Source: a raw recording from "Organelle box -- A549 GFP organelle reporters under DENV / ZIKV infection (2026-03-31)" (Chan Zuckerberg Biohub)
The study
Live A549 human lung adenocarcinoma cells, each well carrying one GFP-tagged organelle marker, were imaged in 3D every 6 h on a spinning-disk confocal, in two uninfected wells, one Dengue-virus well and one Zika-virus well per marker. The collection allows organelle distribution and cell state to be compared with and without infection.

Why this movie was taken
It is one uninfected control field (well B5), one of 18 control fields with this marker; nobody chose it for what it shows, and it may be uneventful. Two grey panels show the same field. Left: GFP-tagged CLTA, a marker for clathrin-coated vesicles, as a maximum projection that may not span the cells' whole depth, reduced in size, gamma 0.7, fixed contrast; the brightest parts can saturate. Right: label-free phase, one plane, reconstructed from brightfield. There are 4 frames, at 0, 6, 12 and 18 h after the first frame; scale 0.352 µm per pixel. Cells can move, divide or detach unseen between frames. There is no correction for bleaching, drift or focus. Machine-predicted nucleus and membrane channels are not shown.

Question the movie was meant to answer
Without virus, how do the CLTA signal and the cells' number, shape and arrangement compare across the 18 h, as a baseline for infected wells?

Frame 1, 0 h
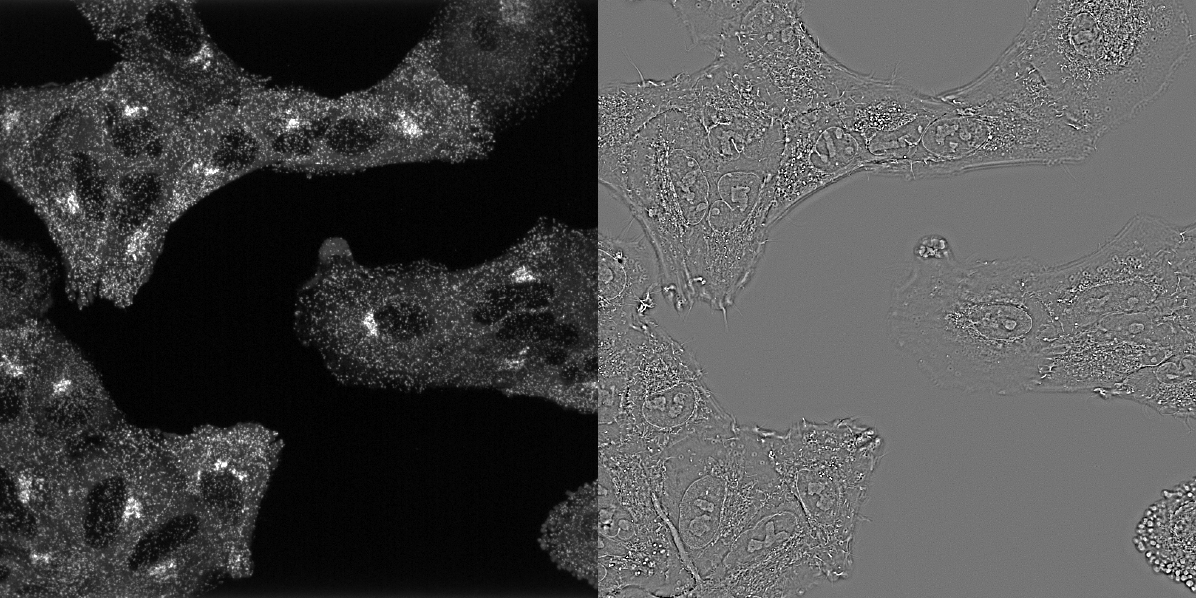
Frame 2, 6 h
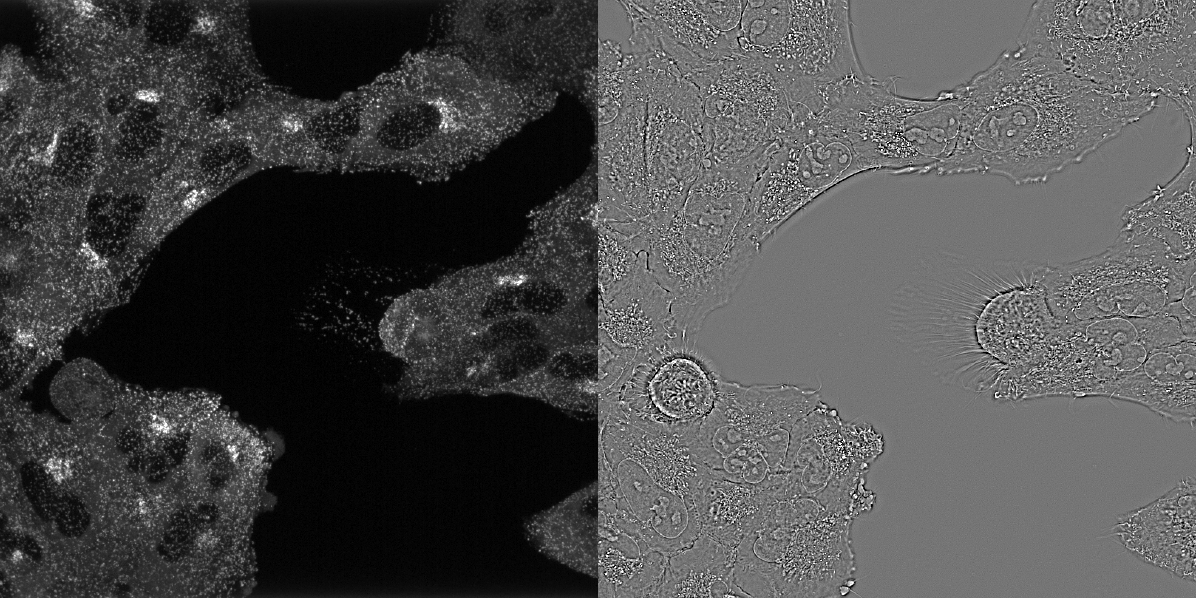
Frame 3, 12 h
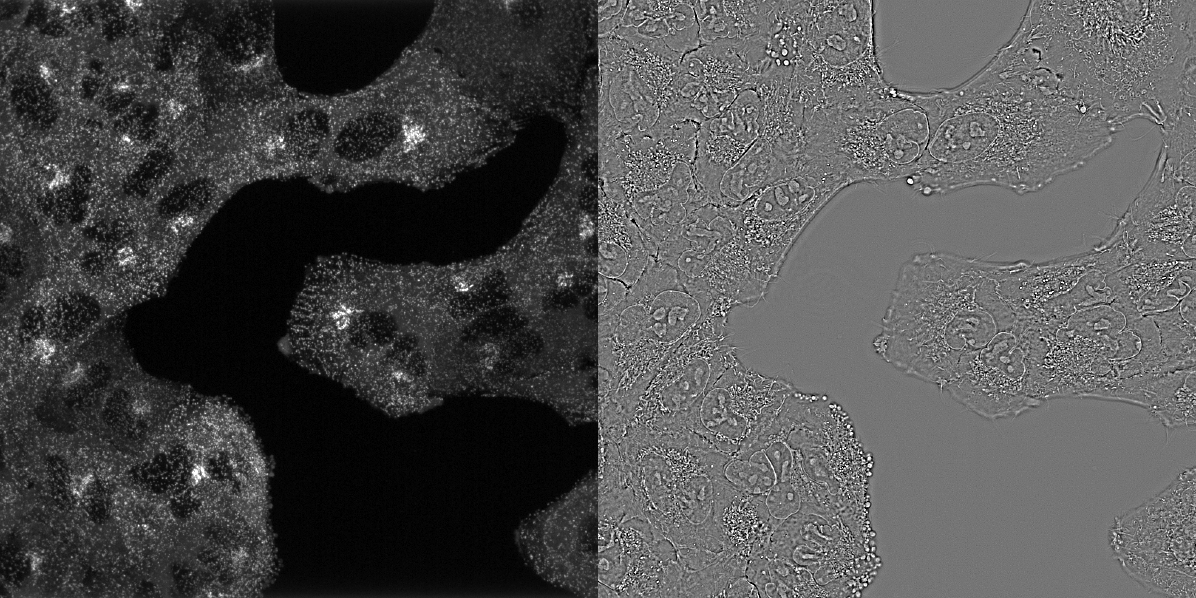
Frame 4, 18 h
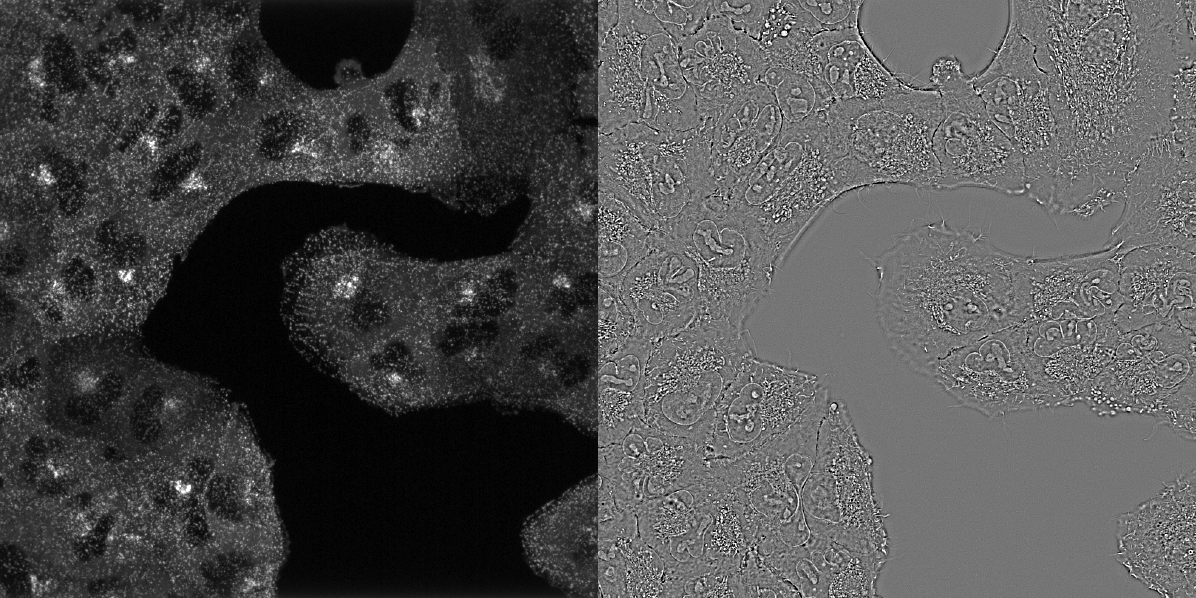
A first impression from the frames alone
CLTA rows appear only after rounding and respreading and last at least 6 h. At 0 h the tip lamella's puncta look scattered. At 12 h, after the fibre stage, puncta form short inward rows, and rows are still there at 18 h. They lie roughly parallel to the earlier fibres at mid-margin. This could be a spatial memory in which fibre-anchored adhesions or clathrin template later pit positions. It could equally reflect current radial actin and adhesions in any spread lamella. Persistence of the pattern does not show that individual puncta persisted.

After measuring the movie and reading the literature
Clathrin rows and spot positions outlast cell rounding
In one colony-tip region where a cell rounded up and spread out again, clathrin spots lay in rows 6 and 12 hours later, mostly near the direction of the earlier anchoring fibres, and about half of the fibre spots matched spot positions 6 hours before and 6 hours after; why is untested.

Not testable here: what makes the rows (no actin, adhesion or integrin channel), what happened between 6 h frames, and whether the sequence recurs. It was seen once, in 1 of 6 movies.

Seen: at 0 h the cell at the tip of the right-hand island is flat with scattered clathrin spots. At 6 h it is round, with a fan of fibres carrying CLTA spots. At 12 and 18 h the region is flat again with short rows. Division is inferred.

The rows are more than chance: 0 of 7 windows beat jittered spots at 0 h, 2 of 7 at 12 h and 4 of 7 at 18 h; the two highest radial scores of 2,860 edge windows are here at 12 h. They do not require observed rounding: another uninfected cell, in another well, has rows of similar strength with no rounding in its four frames.

Do they remember the fibres? Of six windows with secure rows, four are within 8° of the old fibres, including two at 18 h where the edge normal has turned 23 and 45° away from the rows. That favours the old axis over the current normal. But two 18 h windows lower down are 27 and 48° off. These lie near the edge tangent, toward which the measure is biased. The windows overlap in one lamella, and a lamella that simply keeps a horizontal axis would do the same. So memory is possible at mid-margin, not shown, and not a rule for the margin. My earlier, firmer rejection used 12 h lower-left angles that prove to be within noise.

Positions give separate evidence. About half of the 6 h fibre spots match spots at 0 h (22/43) and 12 h (22/44), against about a quarter by chance and better than all 212 shifted controls. At 18 h the match (16/45) is not significant. The shift used is that of the other cells in the field. Weak substrate-fixed signal is general: 15 of 15 consecutive intervals in five other movies, so it is not special to rounding; the tip mid-margin is at the 98th-99.6th percentile within its field.

Projection and size reduction are unlikely to create matched positions or one local axis; depth differences could hide rows at 0 h.

The nearest opened paper shows αVβ5 sites in C2C12 surviving mitosis and being re-used, with clathrin leaving retraction-fibre sites until respreading. Shape memory by retraction fibres is known. What is left as new is CLTA on the fibres in one A549 event, and rows afterwards.

Verdict: rows confirmed; spatial memory partly supported; mechanism untested. Imaging every few minutes with actin, paxillin and β5 integrin would decide it.

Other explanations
1. Memory of the fibres (sites or tracks under old fibres set later rows). For: 4 of 6 significant windows within 8° of fibres, and one 18 h window has rows 11°, fibres 8°, normal -34°; 6 h CLTA rows (17, 19°) resemble 18 h rows (12, 11°); positions match; cos2 to fibres 0.70-0.78, and to the 6 h CLTA axis 0.65-0.79, in the strongest positions. Against: 2 of 6 windows off by 27 and 48°; rows in a cell not seen to round; a horizontal lamella axis before and after would give the same agreement. About 35% for the mid-margin; under 10% as a rule for the whole margin.
2. Rows follow the current edge normal only. 12 h is compatible in part (7 and 26° off); 18 h is against (23-83° off in 4 of 4). About 5%.
3. Projection, focus or filtering. Maximum projection can superpose upper and lower surface spots, which would blur rows more than make them; size reduction and gamma cannot choose this axis in one lamella only. A focus or depth change could have hidden rows at 0 h, where puncta look sharp by eye but depth is not testable. The filter has an edge-tangential bias (median radial score -0.079 over 2,860 windows), so the two near-tangential 18 h windows are less secure. About 5-10%.
4. Fixed camera pattern for the position matches: unlikely (2%), as peaks move with stage shift; border strips do have a fixed artefact and were excluded.

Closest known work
Nearest: PMC10920918 (opened; C2C12, live imaging). Same: αVβ5 sites stay on the substrate through mitotic rounding; daughters respread over them; clathrin re-associates and paxillin is recruited there. Differs: clathrin leaves the sites that anchor retraction fibres until respreading, whereas CLTA is seen on this fibre fan. Left as new: CLTA on the fibres in 1 A549 event and the later rows; I found no row geometry in the passages read.
PMC7614879 (opened; MCF10A): retraction fibres as memory of interphase shape guiding respreading; no clathrin in passages read.
PMC10225744 (passages; U2OS): long-lived flat clathrin lattices; reticular adhesions form at them.
PMC5511353 (passages): plaques show little overlap with stress fibres in N-WASP-knockdown cells.
PMC6148028, PMC9234671: abstracts only, plaques/αvβ5. Lock 2018: seen only as a citation, not opened.

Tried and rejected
- My first conclusion that fibre-angle memory fails generally: withdrawn. It leaned on 12 h lower-left axes (37 and 44°) that do not exceed jitter (0.13 against maximum 0.19; 0.10 against 0.17), and its sectors for rows and fibres did not cover identical pixels.
- "The rows turned between 12 and 18 h": narrowed. Mid-margin axes change only 6 to 12° and 4 to 11°; larger angles are in the lower-left at 18 h.
- Pair-angle test: missed visible rows, not used.
- Phase texture as current-actin read-out and background phase for drift: unusable.
- Spot matching and 6 h row test first returned nothing; rerun in a check.
- Fibre spots matching 18 h spots: not significant by spot count, although cross-correlation peaks at the expected shift.
- Tip 0 to 18 h peak is 1 px off the independent shift in each axis.

